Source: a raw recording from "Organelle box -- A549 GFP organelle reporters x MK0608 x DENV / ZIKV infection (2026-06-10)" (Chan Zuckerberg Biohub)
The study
Live A549 human lung adenocarcinoma cells, each well carrying one GFP organelle marker and one mCherry virus reporter, are imaged with or without dengue or Zika virus, and with MK-0608 (an inhibitor of viral genome replication) or its solvent DMSO.

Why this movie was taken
It is one of 9 fields of the uninfected, DMSO (vehicle) control for the TOMM20 set; the others are uninfected with 30 uM MK-0608 and Zika-infected with either. Fields of one well may overlap and are not independent replicates. Top left: GFP-TOMM20 (mitochondrial outer membrane), a maximum projection that may not span the whole cell depth. Top right: label-free phase, one plane. Bottom left: mCherry pAL17, a Zika translocation sensor; from general knowledge, such sensors are anchored in the endoplasmic reticulum and enter the nucleus when cut by viral protease. Bottom right: merge, GFP green, mCherry magenta. Spinning-disk confocal, 0.352 µm per pixel, fixed contrast, gamma 0.7; bright parts may saturate. Only 4 frames, at 0, 6, 12 and 18 h after the first, so cells can move, divide or detach unseen. No bleaching, drift or focus correction.

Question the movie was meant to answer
Without virus or drug, how do the mitochondria, the sensor's distribution and the cells look over 18 h, as a baseline for the other conditions?

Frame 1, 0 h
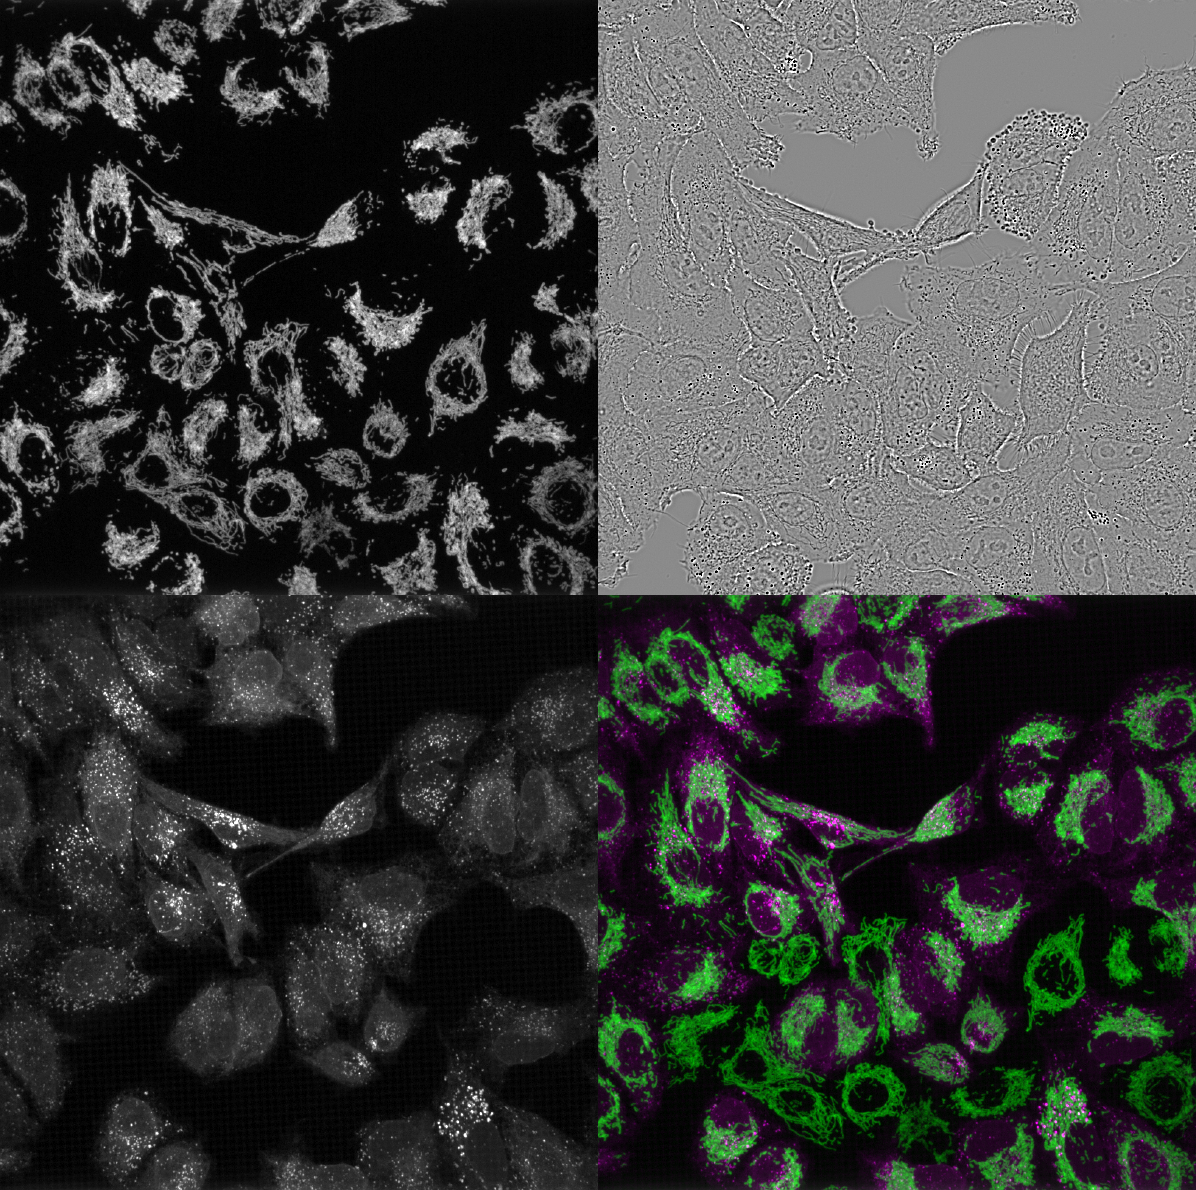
These A549 cells, a lung epithelial tumour line, are growing as an uninfected, vehicle-treated sheet, and GFP-TOMM20 marks the outer membrane of their mitochondria. Mitochondria normally fuse, divide and travel along microtubules, so their layout reflects both cell physiology and cell shape. Zika replicates on ER membranes, and its protease should cut the pAL17 sensor and release mCherry into the nucleus, as shown for a related ER-anchored reporter [PMC9640912]. With no protease here, the well shows how much the organelles and sensor vary by themselves over 18 h.

At the start the cells look healthy: most are spread and in contact, with clear nuclei in phase, around cell-free space that takes up about a tenth of the field. Their mitochondria are mainly threads and dense networks, ringing the nucleus or capping one side of it, with short separate pieces toward the periphery. In the stretched cells bordering the gap, the mitochondria align with the long axis, probably along microtubules.

The sensor varies widely between cells and is nearly undetectable in some. It appears as a diffuse haze plus bright puncta, possibly lysosomes holding acid-resistant mCherry [PMC3931630], or aggregates; the puncta-rich cells lie mainly on one side of the gap. Many nuclei are about as bright as their cytoplasm, perhaps partly from ER above or below them, so weak nuclear mCherry alone cannot signify infection. Two small adjacent cells with matching mitochondrial rings may be recent daughters, but no division was seen.

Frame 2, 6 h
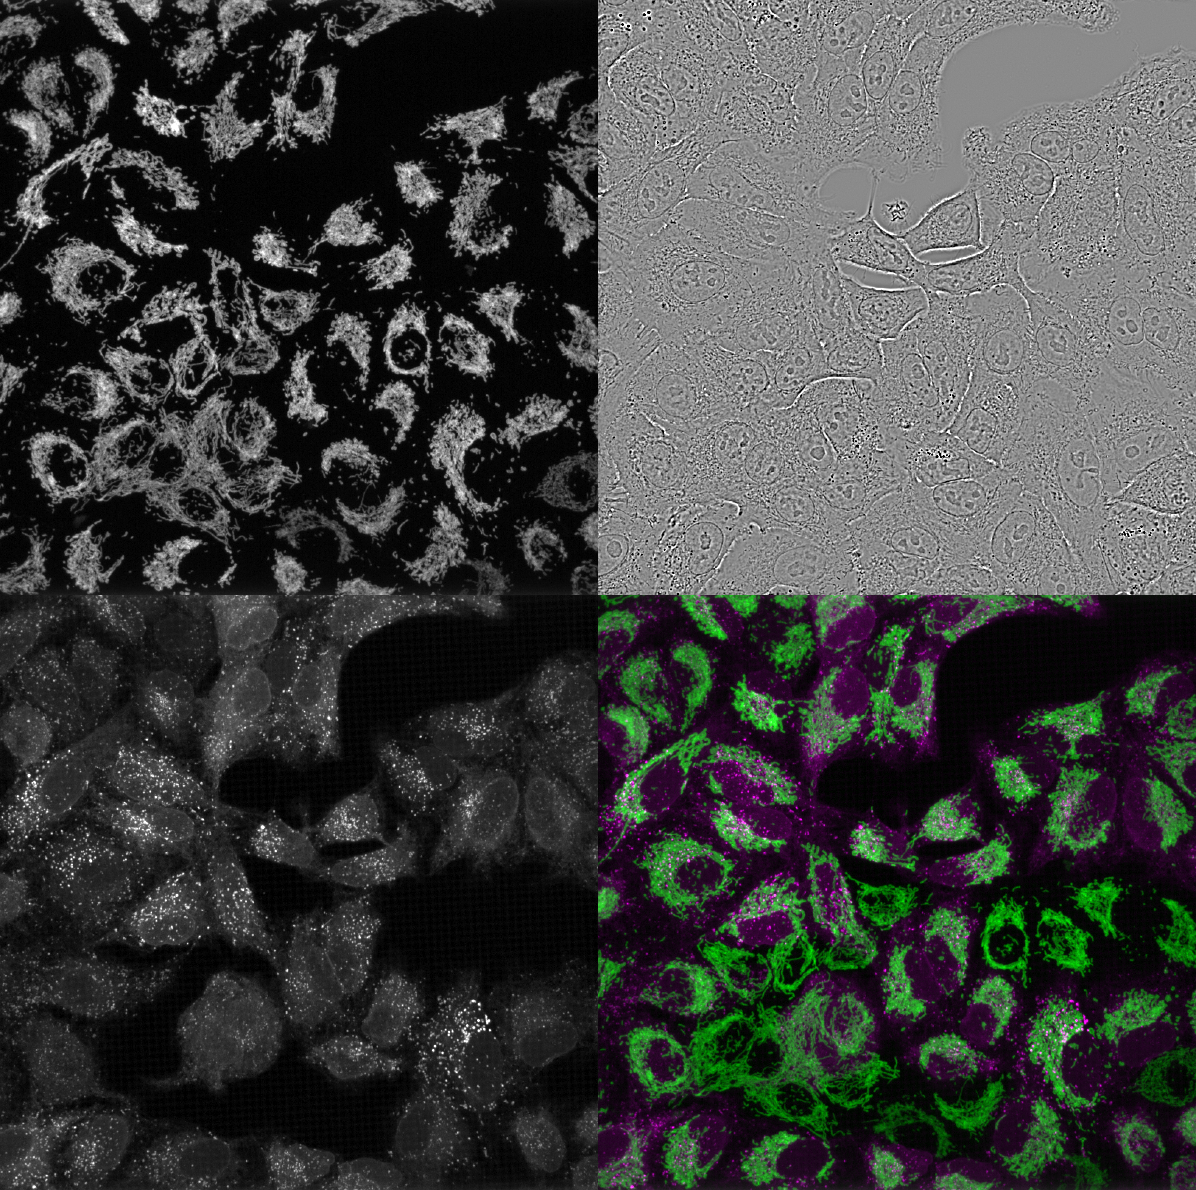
The cells are closing the free space in their sheet, mainly by migrating and spreading, as motile epithelial cells do at an open edge. Cell-free space has fallen from about 11% to 6% of the field: the inner part of the gap is reduced to a pocket and thin slits, the outer part is still open, and the notch in the sheet's lower corner is covered. Cells may also be dividing: among the sensor-poor cells on the far side of the sheet, two similar round nuclei now abut, as recent daughters would, but 6 h sampling cannot show a division.

Mitochondrial layout follows cell shape: where slender cells spanned the gap, compact, polygonal cells now sit with mitochondria gathered around or beside the nucleus, probably because their microtubule tracks have been rearranged. Threads and networks persist elsewhere, with no sheet-wide fragmentation. The small sensor-poor pair seems, by position, to have spread and enlarged, which fits recent daughters but does not prove it.

The sensor remains a haze with puncta and varies between cells; its nuclear signal shows no general rise, as expected without protease. A small granular body in the gap may be a detached fragment or a dying cell, but most cells look healthy.

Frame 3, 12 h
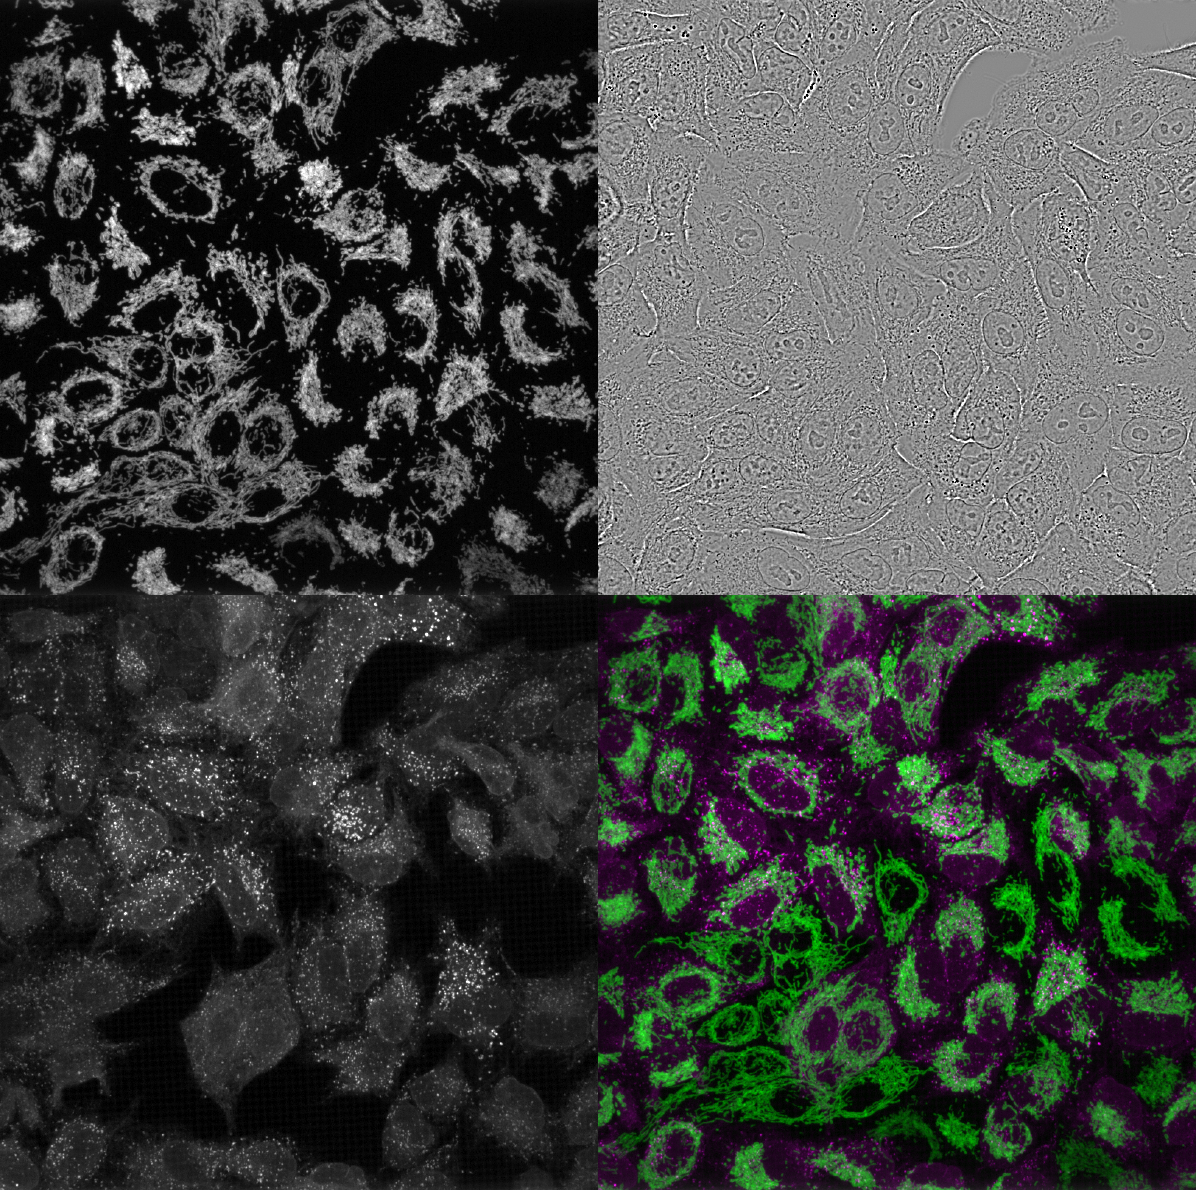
The sheet has almost sealed itself, with only about 2% of the field still cell-free. The inner pocket and slits are covered, and the openings left are a narrow wedge and the outer corner. Most compact cells there have flattened into their neighbours, but one remains compact and sharply outlined in phase. Migration and spreading probably still drive closure, with any divisions unseen.

As crowding increases, mitochondria remain tied to each cell's shape. In the sensor-poor cluster, the tangled networks have become long, parallel threads in stretched cells, extending well beyond the cluster. This suggests that the cells elongated and their microtubule tracks aligned. Elsewhere, nuclear rings, one-sided caps and short peripheral pieces coexist, so neighbouring untreated cells differ in mitochondrial form without virus or drug.

The compact cell now carries the field's densest cluster of sensor puncta, perhaps because its contents are gathered into a small, thick body. Across the sheet, bright puncta are no more frequent per covered area than before, so a general lysosomal build-up is not supported, and nuclear mCherry still shows no general rise. Two weakly labelled sensor-positive cells, side by side since 0 h with a seam then visible, now adjoin so closely that they look like one cell with two nuclei. The granular body in the former gap is no longer recognisable there, its fate unknown.

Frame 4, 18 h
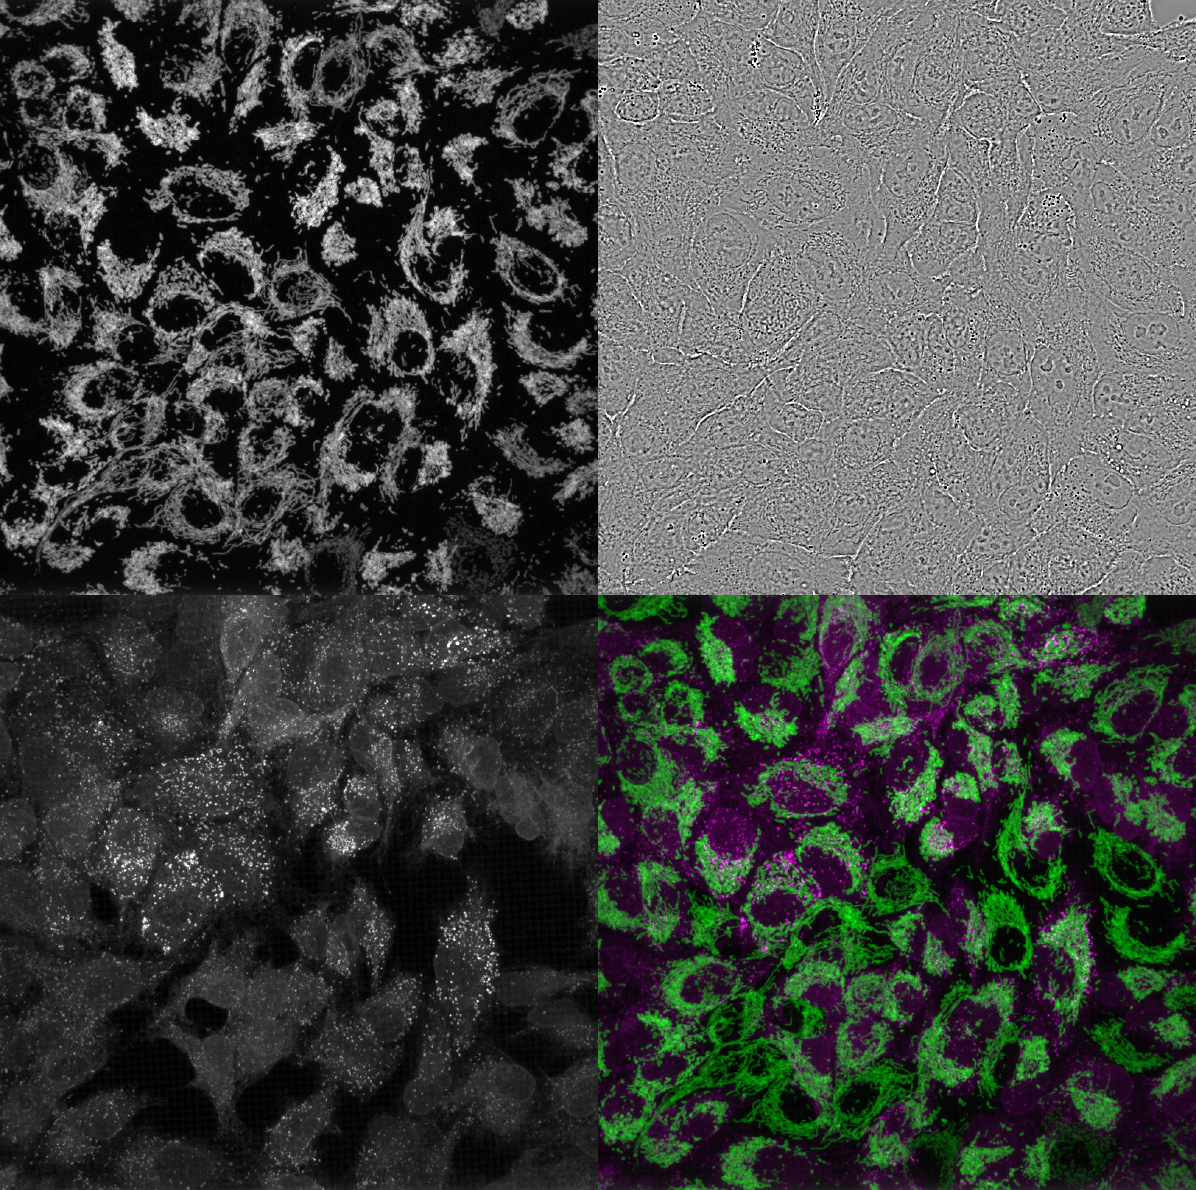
The cells have now closed the wedge, leaving only a sliver of free space at the sheet's far upper corner. They have done more than spread: about 90 nuclei can be counted against about 55 at the start, while the covered area has grown by only about an eighth. Cells have therefore been added, probably largely by division, with arrivals from outside the field possible. The compact cell followed since 0 h is replaced by two small cells with abutting nuclei, a straight border between them, and mitochondria and sensor puncta at their outer ends, so it has probably just divided. Where two weakly labelled cells lay, at least three nuclei now share the same sensor level, another probable division.

Mitochondria have reorganised locally. The sensor-poor cluster keeps some long threads, but its parallel bundle is less uniform and other cells' mitochondria now lie among it, probably as cells shift and overlap. One large cell's nuclear ring has become broader and less even but still holds a network, while networks and caps persist elsewhere.

Neighbouring cells on one side of the former gap hold dense, coarse sensor puncta, as cells in that region did earlier; puncta per covered area have not risen, so this shows lasting differences between cells rather than progressive accumulation. Nuclear sensor varies without a general rise. The baseline thus includes crowding, growth and mixed mitochondrial forms, without widespread fragmentation or obvious cell death.

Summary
A549 cells form a motile, growing epithelial sheet. Their mitochondria follow cell shape, probably along microtubules, and the pAL17 sensor, thought to be ER-anchored, should stay uncut without viral protease. At 0 h, spread cells surround a large gap, with slender cells bridging it and holding mitochondria in line with their long axes. Cell-free space falls from about 11% of the field to 6% at 6 h, when compact cells sit in the inner gap, 2% at 12 h, and a corner sliver at 18 h. Migration and spreading probably drive closure, but nuclei also rise from about 55 to 90, about 1.4-fold per covered area, so division or arrival adds cells. A compact cell followed to 12 h is replaced at 18 h by a pair that looks freshly divided. As crowding grows, mitochondrial threads in a sensor-poor cluster become long and parallel by 12 h, then less uniform by 18 h as other cells' mitochondria lie among them. Elsewhere, rings, caps, networks and short pieces coexist throughout. The sensor stays a haze with puncta, bright and coarse in some cells from 0 h, without a general rise in puncta per covered area or in nuclear signal.

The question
Partly answered. All four frames show that, without virus or drug, mitochondria vary between neighbours and rearrange with cell shape, without sheet-wide fragmentation. The sensor varies from almost undetectable to bright, and many nuclei match their cytoplasm from 0 h, so weak nuclear mCherry alone cannot indicate cleavage. A strong, even nuclear fill is different: it appears by 18 h in many cells of a Zika-infected vehicle field, but not here. Phase shows a largely healthy sheet filling its gap by 18 h, so time and crowding change together in this baseline. Two of three other fields of this well also begin with a gap and nearly fill it, but they are not independent replicates. One field cannot give the well-to-well spread, and 6 h sampling hides the divisions themselves, deaths and identities. Nor can it alone show effects of virus, MK-0608 or DMSO, since it lacks those comparisons and an untreated control.

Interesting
1. Sensor-poor cells form clusters, and the lower cluster has conspicuously long mitochondrial threads, especially at 12 h. Related cells may have lost or silenced the reporter; alternatively, crowding alone may shape the threads. Clustering is fairly clear, ancestry unsure. Test by frequent imaging with lineage tracking, reporter DNA and transcript measurements, and thread length compared at matched density.

2. Puncta-rich cells stay gathered on one side of the gap from 0 h to 18 h, while bright puncta per covered area stay flat. Related cells may share high expression or slow lysosomal clearance. The pattern is moderately clear, the cause a guess. Test with lineage tracking, a lysosomal marker, protease inhibitors and a cleavage-site mutant, since lysosomal mCherry may survive without viral cleavage.

3. Refractile granules crowd some cells in phase, notably along the margin of one cell or close pair beside the gap at 0 h, where they are no longer recognisable at 6 h. They could be lipid droplets, vacuoles, surface blebs or lamellar bodies, which A549 cells form mainly in long culture [PMC5085087]. Their presence is clear, their identity unknown. Test with membrane, neutral-lipid and lysosomal dyes, then electron microscopy.

